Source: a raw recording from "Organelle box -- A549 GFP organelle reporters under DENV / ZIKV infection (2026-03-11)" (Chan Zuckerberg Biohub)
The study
Live A549 human lung adenocarcinoma cells, each well carrying one GFP-tagged organelle marker, were imaged in 3D every 6 hours on a spinning-disk confocal under four conditions: two uninfected replicate wells, Dengue virus and Zika virus. With this marker there are 17 uninfected fields (wells A2, B2), 9 Dengue fields (C2) and 9 Zika fields (D2).

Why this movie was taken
It is one uninfected control field, from well B2, for comparison with the infected wells. Nobody chose it for what it shows, and it may be uneventful. Left panel: GFP-tagged LAMP1, a marker for lysosomes, as a maximum projection that may not span the whole cell depth, shown with gamma 0.7; the brightest parts can saturate. Right panel: label-free phase of the same field, one plane, reconstructed from brightfield. No nuclear, membrane or infection channel is shown. There are 4 frames, at 0, 6, 12 and 18 h after the first frame; 0.353 µm per pixel. Cells can move, divide or detach unseen between frames. Contrast is fixed across movies; bleaching, drift and focus are not corrected.

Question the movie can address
In uninfected cells, what are the brightness and distribution of the LAMP1 signal, and the shape and number of the cells, at each time point, and do they differ between time points or between cells?

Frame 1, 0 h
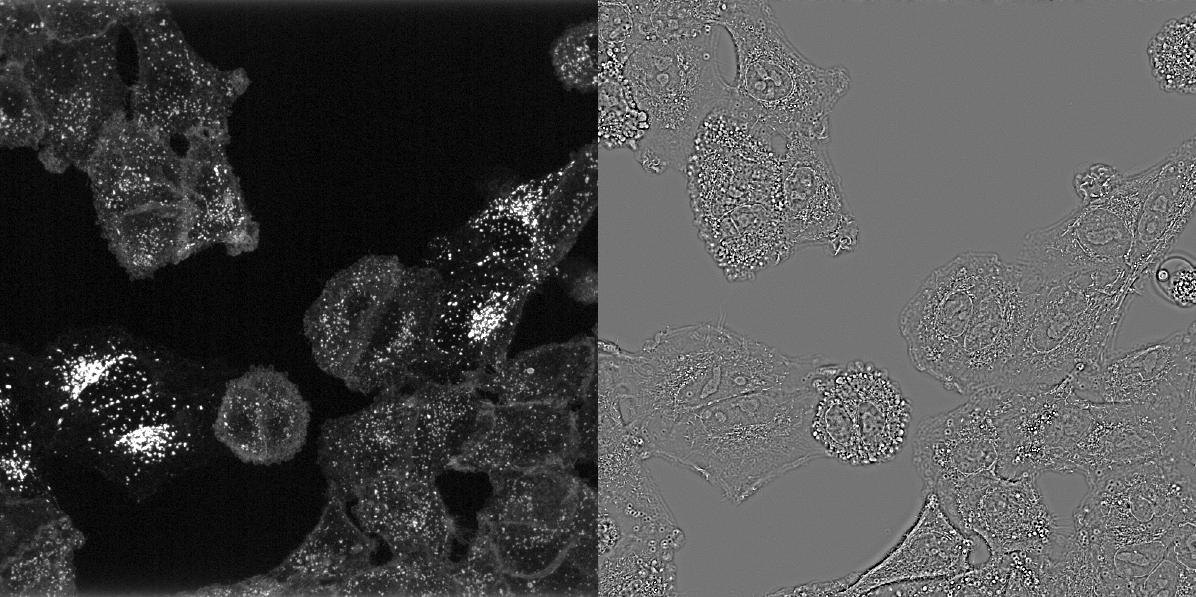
A549 cells are epithelial tumour cells that spread on the substrate, stick together in islands and divide. Their lysosomes are acidic compartments that digest material from endocytosis and autophagy. LAMP1, an abundant glycoprotein of the lysosomal membrane, arrives from the Golgi either directly or by way of the plasma membrane and endocytosis. In mammalian cells generally, dynein gathers lysosomes near the nucleus and kinesins carry them outward. This uninfected field provides a baseline for judging what Dengue or Zika changes.

The cells already differ strongly. In a flat, well-spread pair, intense LAMP1 puncta crowd beside each nucleus, with others scattered outward and almost no surface haze; a few cells in the elongated group across the gap look similar. Most other cells carry small, dim, dispersed puncta over a diffuse signal that also outlines cell borders, which suggests some LAMP1 at the plasma membrane. Different reporter levels or sorting, or different lysosome load, could explain this split; one frame cannot say which.

Most cells are attached and spread, with open substrate between islands. A compact, granular body beside the bright pair holds two nuclei with a LAMP1-marked boundary between them, so it is probably two closely joined cells, perhaps recent daughters.

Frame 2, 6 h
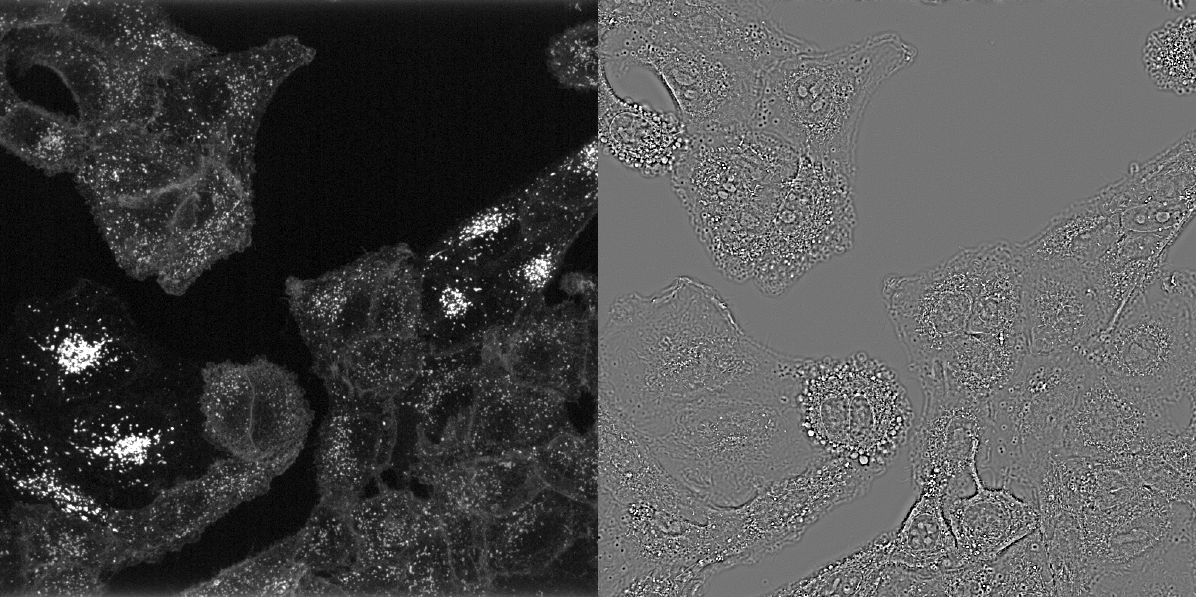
The cells are migrating and spreading over open substrate, and the upper bright cell has drawn its lysosomes inward. Its LAMP1 cluster is now rounder, with about 28% of bright signal more than 8 µm from the cluster centre against 42% before. The lower bright cell was already clustered and has not tightened (36% to 41%); short rows of puncta radiate from it. Clusters with radial rows fit dynein-driven transport along microtubules toward the centrosome, though neither is labelled. The puncta between the nuclei have thinned mainly as the two clusters moved from about 30 to 37 µm apart and the upper cell gathered its own. That cell has pushed a broad, ruffled edge some 17 µm into free space, so it is still actively spreading. Below the pair, a neighbour carries bright but loosely scattered puncta, so brightness and clustering do not always go together.

Across the gap, the two earlier bright masses have given way to three smaller, tighter clusters. Each holds roughly half to two thirds of the signal of either earlier mass, so the lysosomes may now be shared among more cells after a division, or a cell with scattered puncta may have gathered them.

Dim cells remain dim and dispersed, so the difference between cells lasts at least 6 h, perhaps through reporter expression or sorting. One elongated dim cell now reaches the two-nucleus body, whose LAMP1-marked boundary is sharper, supporting two joined cells. They have spread only slightly, from about 34 to 37 µm across, which weakens the idea that rounding reflected very recent division.

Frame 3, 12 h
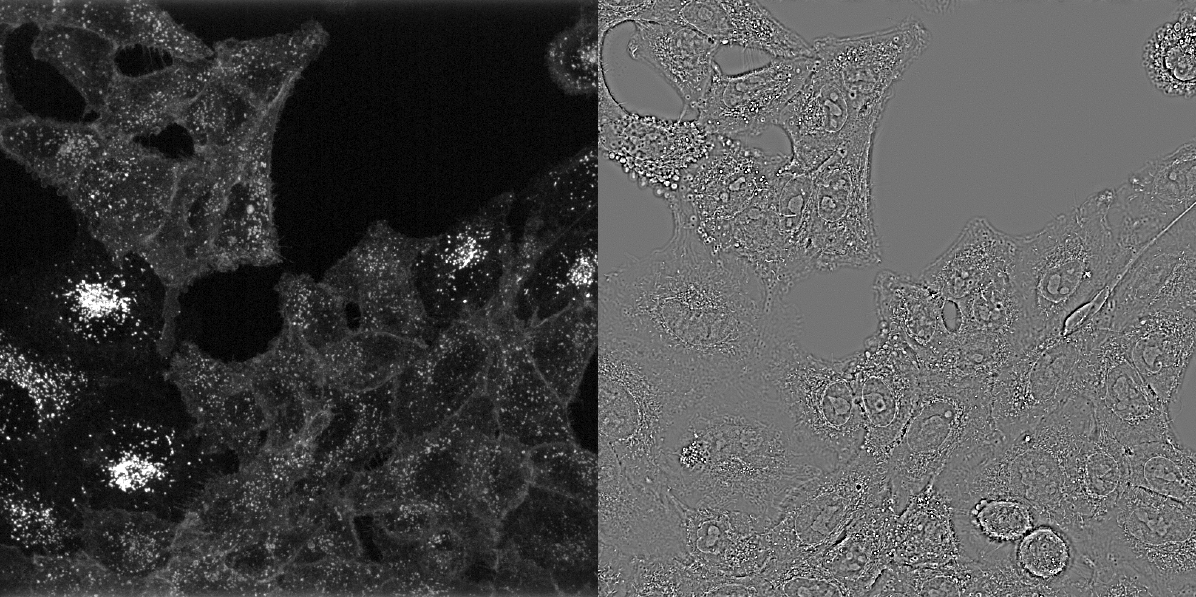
The cells are closing the space between islands by spreading and forming new contacts. The compact two-nucleus body is no longer there; two flattened cells with separate, closely apposed nuclei lie in the same place, joined to the neighbouring sheet. They are probably the same pair, now spread, which would mean its earlier rounding was slow attachment rather than a fixed state. The upper island sends a narrow process toward them, leaving an enclosed patch of bare substrate, and the holes between its own cells have become larger and more numerous, probably because migrating cells pull unevenly on weak contacts.

The bright pair has moved apart, from about 37 to 62 µm between clusters, yet each cell keeps its perinuclear LAMP1 cluster, so lysosome gathering persists through migration. The upper cell's nucleus is over 30 µm long, larger than most nuclei in the sheet. Two cells with loose puncta of intermediate brightness lie beside the pair; such a neighbour was already present earlier, so the population is graded rather than split in two. Across the gap, two bright clusters remain, with only sparse puncta in a cell at the field edge; the third clustered cell probably moved out or dispersed its lysosomes.

Two touching cells in the lower sheet are rounded, each roughly 20 µm across with LAMP1 puncta inside, perhaps new daughters, though detachment or early death could look similar.

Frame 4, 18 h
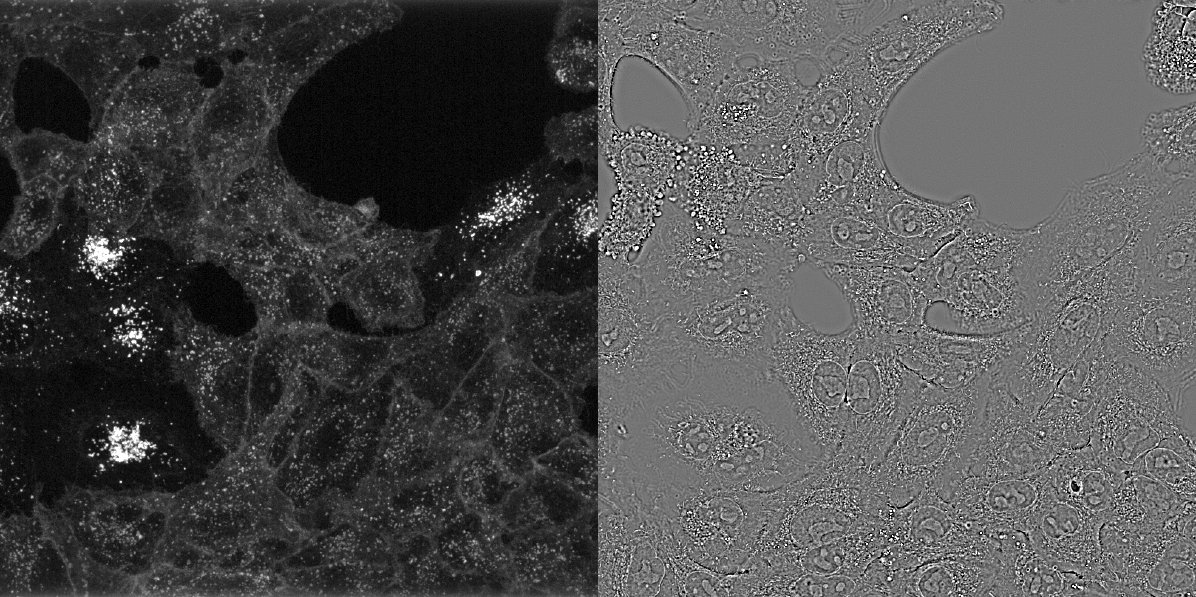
The cells have fused their islands into one nearly continuous sheet, which now covers close to nine tenths of the field. The upper island has merged with the lower sheet, the enclosed bare patch has shrunk, and the largest remaining gap has a smooth, concave edge, suggesting tension along the bordering cells. The flattened pair still abuts along a straight LAMP1-marked border. The two rounded cells are gone, and spread cells with two similar nuclei about 20 µm apart lie in their place; this favours respreading daughters over death, although replacement by neighbours is possible.

The lower bright cell has tightened its perinuclear LAMP1 cluster: only about 6% of bright signal lies more than 12 µm out, against 23% at 12 h. Two groups of nucleoli flank this single cluster, so the cell may be binucleate, have a lobed nucleus, or overlap a neighbour. Near the upper bright cell there are now two clusters, the new one smaller and looser. Each has its own nucleus, which argues against one nucleus's lysosomes simply splitting; an intermediate cell may have moved in, or the upper cell may have divided unequally. The droplet-filled upper cells have modest LAMP1 that does not visibly ring the droplets, so these are probably lipid droplets, though lamellar bodies are not excluded.

Over 18 h the bright and dim classes persist, but puncta in the dim cells have dimmed gradually, the brightest tenth by over a third, while diffuse LAMP1 stayed level. Lower lysosomal LAMP1, bleaching or focus could contribute. Infected wells must be judged against both this drift and the cell-to-cell spread.

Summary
A549 cells migrate, divide and form epithelial contacts while motors position their lysosomes along microtubules. At 0 h, separate islands held mostly cells with small, dispersed LAMP1 puncta, plus a few with intense puncta already crowded near the nucleus. By 6 h, the upper cell of the bright pair had gathered its lysosomes further, consistent with known dynein-driven transport, and advanced a ruffled edge; its partner's cluster did not tighten until 18 h. Between 6 and 12 h, a compact two-nucleus body gave way to two flattened cells, probably the same pair spreading. At 12 h the islands were joining, and two adjacent rounded cells suggested a recent division. By 18 h those had gone, spread cells occupied their place, and the islands formed a nearly continuous sheet around remaining gaps. The bright pair kept perinuclear clusters while moving from about 30 to 71 µm apart, so lysosome position held while neighbours and cell shape changed. The sheet probably grew by spreading, migration and division together, but six-hour intervals hide their relative contributions.

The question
Partly answered. All four frames show strong differences between cells: most have dim, dispersed puncta with diffuse and border LAMP1, a few have intense perinuclear clusters, and some are intermediate throughout. The classes persist, but puncta brightness does shift: in dim cells the brightest tenth of puncta loses over a third of its signal by 18 h, while diffuse signal stays level. Two other uninfected fields, one from each well, also dim, with their diffuse signal falling too, so the drift is not peculiar to this field; bleaching, focus and biology cannot be separated, and saturation hides change in the clusters. Distribution tightens in the upper bright cell from 0 to 6 h and in the lower one only from 12 to 18 h. Cell cover rises from about 67% to 77, 82 and 89% of the field, and by eye visible nuclei rise from roughly 28 to about 45. Exact counts, and growth versus immigration, remain unresolved without a nuclear marker. One field cannot represent all uninfected cells.

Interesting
1. The bright pair has about a third of the LAMP1 haze of dim cells, and its cells are broad and flat with large nuclei. Simple overexpression would be expected to add surface LAMP1, so these cells may sort it differently or be a distinct state, perhaps polyploid; A549 can form flattened polyploid giant cells, shown under drug treatment (PMC6199859). A similar broad cell with clustered bright LAMP1 occurs in the other uninfected well. The contrast is clear, the cause uncertain. Surface versus total LAMP1 staining, DNA content and single-cell clones would test this.

2. The bright pair's lysosomes became more compact as its surroundings filled, but at different times in the two cells. Nutrient depletion gathers lysosomes near the nucleus in HeLa cells (PMC8938454); the different timing fits cell-by-cell variation at least as well as a shared cue, and dimming may exaggerate the late change. Confidence is low. Fresh medium, varied density and dynein inhibition, imaged every few minutes, would separate these.

3. The large gap at 18 h has a smooth, concave border, and a smaller gap is rounded. In other epithelia, concave edges favour contractile purse-string movement over crawling (PMC12527913), so cells here may share an actin cable, or simply stretch between adhesions. Confidence is moderate for tension, low for a cable. Actin and myosin labelling with laser cutting of the edge would distinguish them.

